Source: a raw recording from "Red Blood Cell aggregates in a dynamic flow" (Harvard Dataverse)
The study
The authors film human red blood cells in their own plasma, sheared by a co-flowing stream in a microchannel, and detect aggregates automatically. The collection compares two samples, three hematocrits (5, 10, 15%) and five flow rates (5 to 35 µL/hr), one recording each; sample and temperature are confounded (#6 at 23 °C, #11 at 37 °C).

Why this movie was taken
It is the sample #11 recording at 15% hematocrit, 37 °C, 7.5 µL/hr, listed shear rate 9.0/s. Transmitted light, 20X, one panel cropped to the blood layer: entraining fluid above, wall below, flow right to left (all inferred). Only the processed video exists. Tint is not a stain or an identity: it codes detected size in each frame, indigo/blue (smallest) through cyan, green, yellow and orange to red (largest); order inferred, limits unknown. Black circles appear to mark centroids. Touching or overlapping cells can be tinted as one object, so a colour change need not mean binding or break-up. Motionless specks are probably dirt. 60 frames, 0.125 s apart (subsampled from 160 frames/s), about 0.54 µm/pixel (inferred). Time since flow onset is unknown; no stimulus is recorded.

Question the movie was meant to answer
How are the cells grouped in the flowing layer under these conditions, and do the detected sizes vary over the recording?

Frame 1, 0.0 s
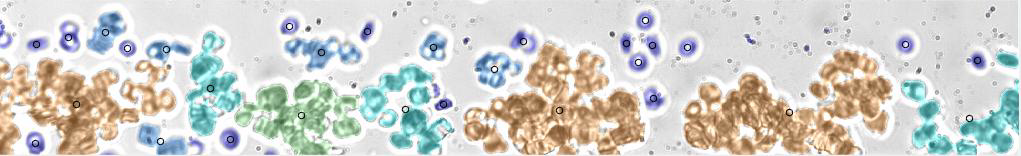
Human red blood cells are travelling in their own plasma as a sheared layer, dragged along by a second stream beside them. At low shear, red cells are known to stick together reversibly: large plasma proteins, chiefly fibrinogen, draw the flexible discs together, either by bridging their membranes or by being depleted from the gap between them. Flow pulls against this weak attraction, but it also brings cells into contact, so aggregate size reflects a balance of joining and separating. This recording, at a listed 9.0/s, 15% hematocrit and body temperature, asks how cells group under that load and whether the groups stay the same size.

The layer already holds a very uneven mix. Several of the largest detected clusters, each of apparently dozens of cells and about 95 to 115 µm along the flow, lie toward the inferred wall, with cell-poor plasma gaps between them. Single cells and small groups are more common toward the entraining fluid. In the close-up, rounded cells project from a crowded interior where outlines overlap, more like an irregular clump than one straight rouleau. Such clustering fits shear too weak to disperse the cells, though a single frame cannot separate adhesion from cells merely touching or overlapping in depth.

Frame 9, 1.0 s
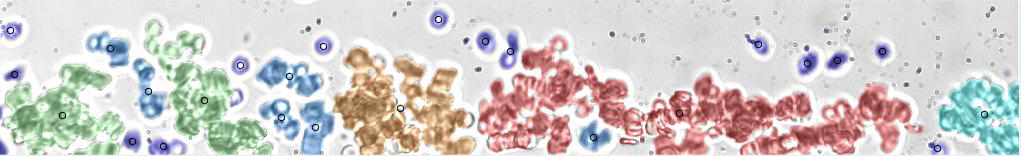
The suspension is being carried through the field as a train of large, flexible clumps, and the cells do not all move together. Two single cells at nearly the same distance from the wall covered about 110 and 150 µm in this second. They probably lie at different depths, where the flow differs, so cells can slide past or over one another without touching.

The largest object now spans roughly 230 µm, but this is not clear evidence of new binding. Its two parts already abutted 0.125 s earlier as separate objects, and other neighbouring clumps were counted apart, then together, then apart within a few frames. Real contacts may form and open at these narrow junctions, but detection alone could do the same.

Adhesion has better support than in the first frame: some groups show close parallel ridges, as expected of discs stacked face to face. The clumps thus look like short rouleaux packed irregularly, held loosely enough to shift while 9/s shear fails to disperse them.

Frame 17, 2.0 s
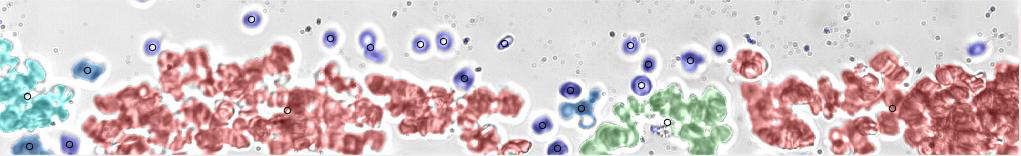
The clumps keep rearranging as they advance. The roughly 230 µm object at 1.0 s was counted as parts of several objects by 1.4 s, with plasma visible between its middle and trailing portions. A weak junction there may really have opened. By 1.9 s the leading and middle portions were largely counted together again, so the similarly long object now is a regrouped train, not one that stayed intact or grew steadily.

The cells now show a stronger speed difference. From 1.4 s one sharp, narrow cell, probably edge-on, travelled at about 350 µm/s and overtook haloed single cells moving at about 65 µm/s at a similar distance from the wall. It crossed close to others without staying with them. The slow cells probably lie near the channel floor or roof, so overlap in projection need not mean adhesion.

A denser mass, its outlines stacked several deep, is entering upstream. Detected size therefore also reflects which part of the train is in view.

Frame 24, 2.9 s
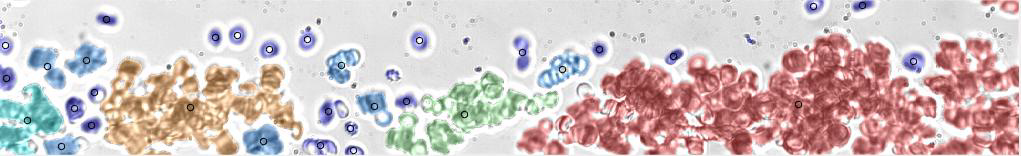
The whole suspension is speeding up as the dense upstream mass moves into view. Single cells at fixed distances from the wall have accelerated since about 2.3 s, one about 65 µm out from 73 to 110 µm/s and one near 82 µm from 142 to 173 µm/s, while the mass itself has gone from about 120 to 170 µm/s. Its discs crowd several deep, it extends at least 260 µm to the field edge, and the layer has thickened from about 38 to 44 µm. A stronger feed of blood probably brings both the speed and the crowding, so this is delivery, not growth by adhesion. Behind its core, a looser region of short stacks follows.

The best evidence for adhesion so far is a small group of several cells along the outer edge of the clumps. First counted with the mass front, it then travelled about 220 µm at roughly 250 µm/s, faster than the wall-side clumps, alternately lengthening and compacting as if tumbling, yet stayed together. Attraction among its cells probably resists this load. A second, ridged stack was later counted apart from the mass front, which could be detachment or merely passing over it.

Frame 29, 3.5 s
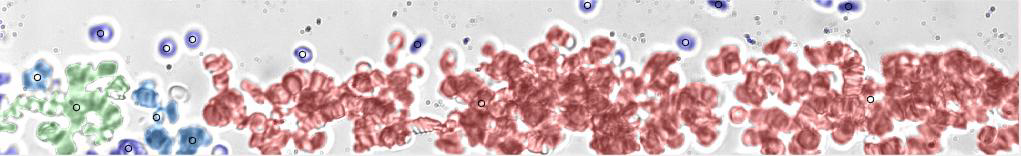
The flow keeps accelerating, and cells at different distances from the wall are being carried past one another faster. Since 2.9 s the dense mass has gone from about 170-190 to 275 µm/s and one single cell 82 µm from the wall from about 175 to a peak near 230 µm/s, while cells nearest the wall rose from about 80-90 to 125 µm/s. The layer has thickened to about 50 µm. The load on the clumps is therefore not constant during this recording.

The second ridged stack travelled about 180 µm, speeding up from near 200 to over 300 µm/s, and overtook the wall-side cluster ahead of the mass. It was counted as that cluster's arm at 3.3 s, separately at 3.4 s and with cells at the merged front again at 3.5 s. Such switching fits passing or brief contact better than binding, while adhesion probably kept its own cells together. Passing therefore now seems likelier than detachment for its earlier separation from the mass front too.

The cluster's outer cells ran ahead and were counted apart by 3.4 s, while cells nearest the wall lagged. The mass then closed on the remainder, and the two were counted as one. A second packed region has arrived upstream. Just ahead of it, ladder-like ridges follow an arch, the clearest sign yet of a bent rouleau within an irregular clump.

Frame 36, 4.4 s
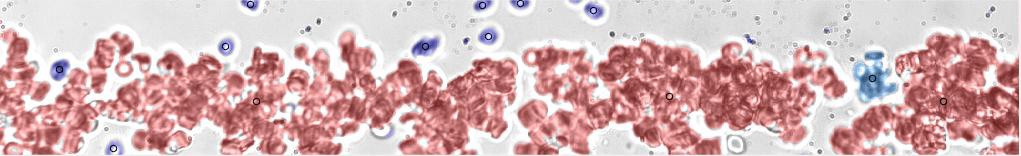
The layer has become an almost continuous train of clumps, because the densely packed section of the suspension has arrived while the flow stays fast and the layer has thickened to about 54 µm. The first packed mass passes downstream and loosens into short stacks with plasma between them, while two compact lobes follow it. At 4.0 s a plasma notch divides these lobes; by 4.4 s the trailing one, travelling roughly 270 µm/s, has closed on the slower leader at about 165-170 µm/s, and their dense parts abut. Unequal speeds thus press clumps together, giving cells a chance to adhere, though overlap in depth could look the same.

Flow also separates groups: a small cluster at the front of the next clump runs ahead at about 300 µm/s and is counted alone by 4.4 s. Cells beneath it, nearest the wall, appear to lag, as shear would predict.

The largest object already reaches about 495 µm at 3.8 s, nearly the whole field, is split by 3.9 s, regains that length at 4.3 s and is counted in parts at 4.4 s. Detected size is now limited by the field and by narrow junctions, so it cannot measure adhesive growth. Single cells remain along the outer edge, several moving more slowly than the lobes, probably nearer the floor or roof.

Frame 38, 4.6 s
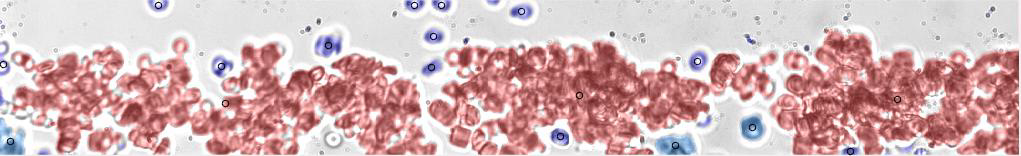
The clumps are deforming as they travel, because their outer cells move faster than those against the wall. In the following clump, the foot nearest the wall led at 4.4 s; by now the outer front, at roughly 240 µm/s against about 115 µm/s for the foot, has drawn level, steepening its face. The two lobes that had closed together still advance as one dense body without a plasma notch. This favours firm contact, though 0.25 s is too short to prove adhesion.

That body was counted with the following clump through the small cluster between them at 4.5 s, then apart at 4.6 s, so this bridge was brief at best.

As the trailing lobe moved on, a round object about 11 µm wide emerged from beneath it, moving at only about 80 µm/s. It was probably overlapped at another depth, not bound. It may be a white cell, or an out-of-focus red cell. Beyond the outer edge, single cells keep their own slower speeds.

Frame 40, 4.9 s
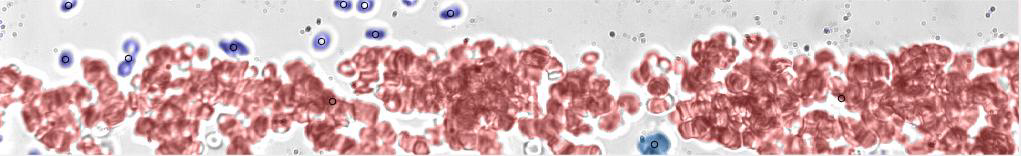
Faster clumps are sweeping over slower neighbours, so overlap keeps changing the apparent grouping. The train was counted as three large objects at 4.6 s, one spanning nearly the whole field at 4.8 s, and two by 4.9 s. Swings this fast fit brief contact or overlap better than adhesive growth.

The round object that emerged at 4.6 s was overtaken by the next clump and counted with it, which strengthens the case for different depths. Nearer the wall, another blurred object travelled at only about 45 µm/s as the dense body passed.

Shear is also loosening the groups. The curved, ridged stack in the small connecting cluster ran ahead at roughly 370 µm/s, leaving loose companions behind and reaching the dense body's outer edge. Its cells probably remain adherent. A plasma cleft now partly separates that body's core from slower cells behind, so the firm contact suggested at 4.6 s does not extend throughout it.

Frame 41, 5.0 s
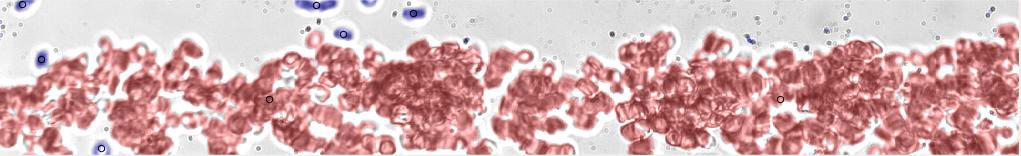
The clumps mostly advance downstream in this interval, with little sign of new joining or break-up. The dense core and the clump behind it both move at roughly 250 µm/s, and the train is still counted as two large objects. In the close-up, the packed core gives way to plasma and a ridged group because the core has moved on. The cleft noted at 4.9 s travels with it and stays open, so the core has not dispersed.

Differences in speed still change which cells count as grouped. Several single cells along the outer edge, slower than the clumps, are now counted with the train as its margin reaches them. The blurred object near the wall is likewise no longer distinct, as the front of the following clump arrives over its position. These are probably overlaps or brief contacts, since 0.125 s is too short to show adhesion. That clump also appears to be closing on loose cells ahead, a possible next contact.

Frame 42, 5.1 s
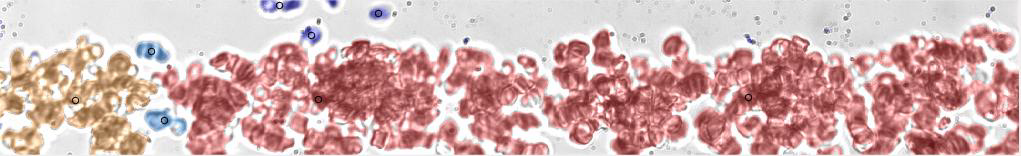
The train keeps moving downstream, and its front, no longer counted with the dense body, looks loosely joined to it. A leading portion of roughly 80 µm and two small groups beside its trailing edge, each apparently of a few cells, now have plasma between them and the dense body. Unequal speeds could open such weak junctions: the leading outer part of the dense body advances at about 260 µm/s and its trailing part at about 140-200 µm/s, while nearby single cells beyond the outer edge move at only 135-155 µm/s. One new separation in 0.125 s could equally be a shift in overlap, so it does not establish adhesive break-up.

The packed core stays compact as it travels, so its crowding in the close-up is arrival, not new aggregation. The following clump still has not joined the loose cells ahead of it; the contact anticipated at 5.0 s remains unconfirmed.

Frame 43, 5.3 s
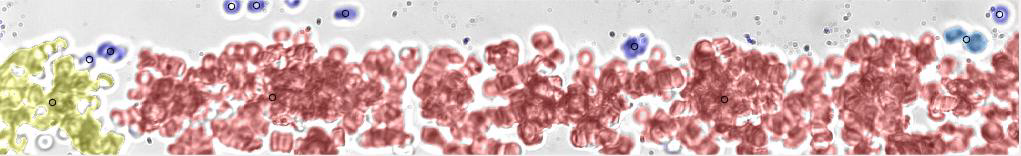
The clumps are still shearing past slower neighbours, and the dense core is itself being drawn out. Its leading outer side travels at roughly 240 µm/s but its trailing side at only about 150, so the core lengthens along the flow while staying packed, as expected of flexible cells that can slide within a clump. The cleft behind it now runs almost cleanly from the outer edge inward. The front of the following clump is closing on the loose cells beyond that cleft, and its leading cells now nearly abut them, so the contact anticipated at 5.0 s may be starting, though adhesion is unproven.

The leading portion remains separate from the dense body, which supports a weak junction there. Its smaller detected size reflects its exit from the field, not break-up.

Outer cells at about 130-175 µm/s are exchanged in both directions: the dense body overtakes one and is counted with it, while another beside the following clump is now counted alone. Such two-way changes fit brief contact or overlap. The altered close-up again shows passage of the core.

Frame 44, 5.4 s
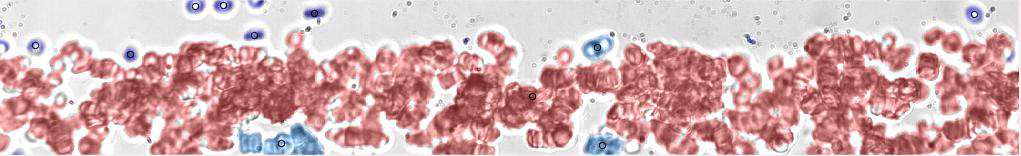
The train has been re-bridged rather than newly assembled: the leading portion, dense body and following clump are now counted as one object spanning the field, roughly 550 µm. A broad plasma pocket still lies between the leading portion and the dense body, so only narrow contacts at its margins, mainly toward the wall, appear to reconnect them. The separation seen since 5.1 s was therefore short-lived in detection. The following clump now also meets the loose cells ahead, supporting the contact anticipated at 5.3 s, but not its adhesion.

Cells nearest the wall show the opposite change: two small groups are now counted apart from the train. They probably lag in slower flow, about 100 µm/s, while the cores pass at roughly 155-210 µm/s, loosening weak junctions or just ending an overlap. At the dense body's front, close parallel ridges suggest short, adherent stacks. Simultaneous joining and separation means this jump in size is not evidence of aggregate growth.

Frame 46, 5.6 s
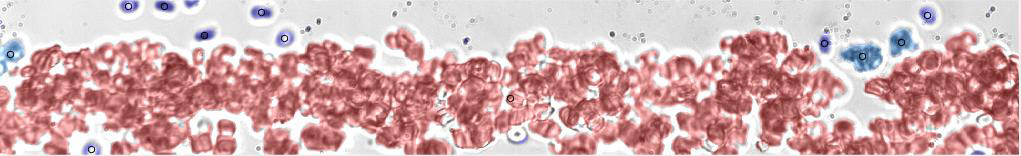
The whole suspension is slowing as its clumps close up. Single cells beyond the outer edge, which held about 145-160 µm/s until 5.1-5.3 s, have dropped to roughly 110-140, and cells nearest the wall from about 100 to 80 µm/s. Because cells at all distances from the wall slow together, the drive on the flow has probably eased rather than the clumps alone dragging more.

The following clump presses up behind the slower loose cells, and the plasma space between them has largely filled, supporting the contact anticipated at 5.3 s. At 5.5 s those cells included a ridged arch, probably a bent rouleau, flexible enough to pack into a neighbour. Whether they adhere remains unproven.

Behind the following clump, a plasma wedge now separates its trailing cells from the next dense mass, and two small outer groups beside it are counted apart. The train is still one object spanning the field, so its detected size hides this rearrangement.

The wall-side groups counted apart at 5.4 s were already recounted with the train by 5.5 s, so that separation was not lasting break-up. One outer cell moves at only about 25 µm/s; counted with the train at 5.4 s, it is alone as the clumps pass, favouring overlap over binding.

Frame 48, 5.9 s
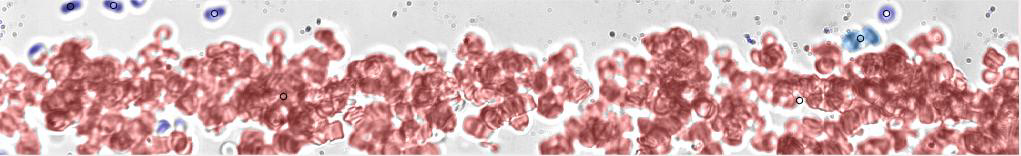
The train is parting in one place while closing in another, so the cells are exchanging neighbours rather than building a larger aggregate. A narrow plasma cleft opens within the following clump, between its looser front and dense core, and continues toward the wall. The train is counted as two objects, roughly 320 and 260 µm long in view, at both 5.8 and 5.9 s. Flow may have opened a weak junction there, though it may yet close again. The slowing continues: outer single cells are down to about 95-140 µm/s and wall-side cells to about 60-70 µm/s, yet the layer stays about 57 µm thick and densely filled.

Behind that core, which travels at roughly 180 µm/s, its trailing cells and the next dense mass have met. The wedge seen at 5.6 s is now crossed by pale cells with plasma holes between them, suggesting a loose bridge whose adhesion is unproven. In the close-up, the bridge replaces the core because the core moved on.

Beside the bridge, a compact, ridged group keeps its cells together, probably by face-to-face adhesion. Another small outer group was counted alone only at 5.8 s, so it did not clearly detach.

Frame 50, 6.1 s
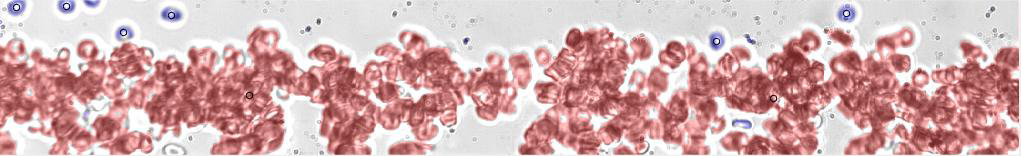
The cleft opened at 5.8-5.9 s is holding: the following clump's looser front and its dense core remain separate as both travel downstream, the core at roughly 170 µm/s. Separation over four successive frames makes real parting more likely than detection flicker, though the plasma gap remains only a few micrometres wide at its narrowest. Farther downstream, a wall-side notch of plasma deepens between two clumps, leaving a narrower bridge of cells toward their outer sides.

Other contacts were only apparent. Two single cells counted with the clumps at 5.9 s now stand alone, yet each kept its pace of roughly 85 or 110 µm/s, without the velocity change expected on release from faster neighbours. They were probably overlapped, not bound.

By contrast, the compact ridged group travels at roughly 200 µm/s and keeps its cells together, supporting face-to-face adhesion. The loose bridge beside it shows wider plasma holes, so firm union with the next mass looks less likely.

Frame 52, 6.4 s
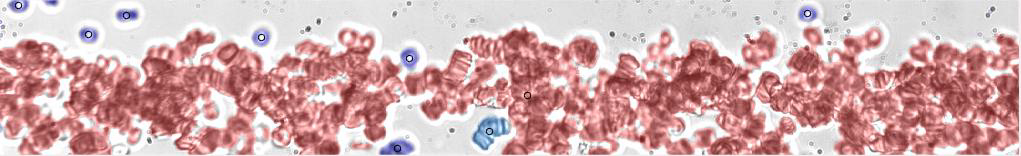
The train has rejoined across the cleft of 5.8-6.1 s, so that parting was probably real but short-lived. A ridged stack at the core's leading face moved ahead at roughly 210 µm/s and reached the slower, looser front, travelling at about 130-160 µm/s; the two are counted together at both 6.3 and 6.4 s. Plasma opened behind the stack as it advanced, while a ladder of close ridges now lies between its tip and the core's outer edge. This could be one short, flexible rouleau letting the stack swing forward, or two separate stacks lying end to end, the leading one already working loose. Whether the stack adheres to the front is unproven.

Near the wall, cells lag: one group moving at only about 20-45 µm/s is left behind by the clump above it, and a ridged group of a few cells at about 110 µm/s is newly counted apart from the core's foot. The slower group had already been counted alone at 6.0 s and with the clumps at 6.1-6.3 s, which favours clumps sweeping past it over repeated binding and release.

Farther upstream, the close-up shows plasma widening ahead of the next mass, which trails its leader slightly.

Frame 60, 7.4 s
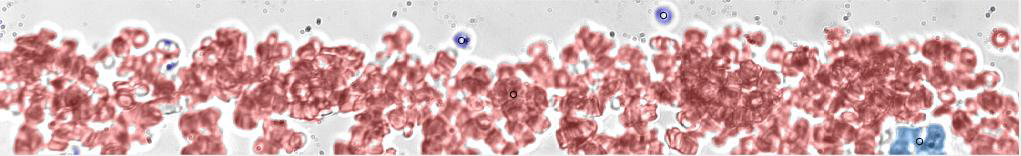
Shear is pulling one adhesive unit out of its clump while carrying it into another. The ridged stack moves at about 225 µm/s, outrunning its slower core, and their spacing roughly doubles by 7.0 s as it enters the looser front. Plasma separates it from the core and from the ladder of cells behind by 6.5 s. The stack's ridges persist, so its face-to-face contacts probably hold better than its junction with the core.

Near the wall, the ridged group at about 110 µm/s overtakes the cell moving at about 25 µm/s. The two are counted together at 6.9 s, but the cell is left behind by 7.3 s, so they passed without lasting binding. Outer groups counted alone at 6.9-7.3 s also rejoin the count.

The train is counted as two objects at 6.5 and 7.0 s, but otherwise as one spanning the field. A compact mass about 60 µm wide has arrived upstream, again showing transport rather than proven growth. Wall-side cells now creep at about 60 µm/s in a layer about 60 µm thick, so slow flow and dense filling persist together.

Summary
Human red cells travel in plasma as flexible clumps, while velocity differences bring cells together and pull them apart. Adhesion, probably promoted by plasma proteins, opposes this load. At 0.0 s, several clumps of about 95-115 µm lie among smaller groups and single cells in a layer about 38 µm thick. From about 2.3 to 3.5 s the whole suspension speeds up: tracked single cells move about 1.5 to 2 times faster, and packed regions arrive as the layer thickens past 50 µm. By 3.8 s one detected object spans about 495 µm. Between about 5.1 and 5.9 s cells at all distances from the wall slow by roughly a third, but the layer stays nearly 60 µm thick.

From about 4 s on it is a nearly continuous train whose junctions keep changing. Its leading portion is counted apart at 5.1 s and linked again at 5.4 s. A cleft opens at 5.8 s, persists through 6.1 s and is bridged by 6.3 s. Between 6.4 and 7.0 s, a ridged stack leaves its slower core and enters the looser clump ahead. Face-to-face contacts probably outlast contacts between clumps. Shear rearranged the clumps without dispersing them.

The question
The movie answers this partly. The cells are grouped mainly as irregular clumps containing short, sometimes bent rouleaux, with fewer single cells and small groups along the outer edge (0.0, 3.5 and 7.4 s). Detected sizes clearly vary: roughly 100 µm clumps at 0.0 s give way to objects spanning half the field at 3.5 s and all of it at 5.6 and 7.4 s, with repeated splits between, as at 5.0 s. Arrival of denser regions, overlap in depth and narrow junctions explain much of this; the authors' related study also reports overlapping planes in a 60 µm deep channel [PMC6053157]. The field truncates the largest objects. The flow was not steady, so the single listed shear rate does not describe every moment. The movie therefore does not show whether adhesive aggregates grew, or what flow rate, hematocrit, temperature or donor contributes.

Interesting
1. Ridged stacks stayed together while passing or changing clumps (2.9–3.5 s, 6.4–7.0 s). Rouleaux may be the durable units and clumps their temporary assemblies. Confidence is moderate, from a few examples. Tracking many stacks, with and without fibrinogen or in non-aggregating buffer, would compare junction lifetimes.

2. Speed, layer thickness and crowding rose together (2.3–4.4 s); speed then fell while crowding stayed. If the frames are evenly spaced, this is a surge in the blood feed or its drive, not aggregation alone. Layer thickness also drifted in two other recordings (36 to 55 µm at 15%, 20 µL/hr; about 55 to 40 µm at 10%, 10 µL/hr), and local hematocrit is known to vary in this device [PMC6053157]. Comparing flow rates from single short recordings is therefore risky. Longer recordings with logged inlet flow, mixed blood and non-aggregating controls would separate feeding from adhesion.

3. A round object about 11 µm wide moved at about 80 µm/s and was left behind by one clump and overtaken by the next (4.5–4.9 s). It could be a white cell near the floor or roof, slowed by the surface, but an out-of-focus red cell is equally possible. Confidence is low. A nuclear dye with confocal imaging would identify it and show its depth.

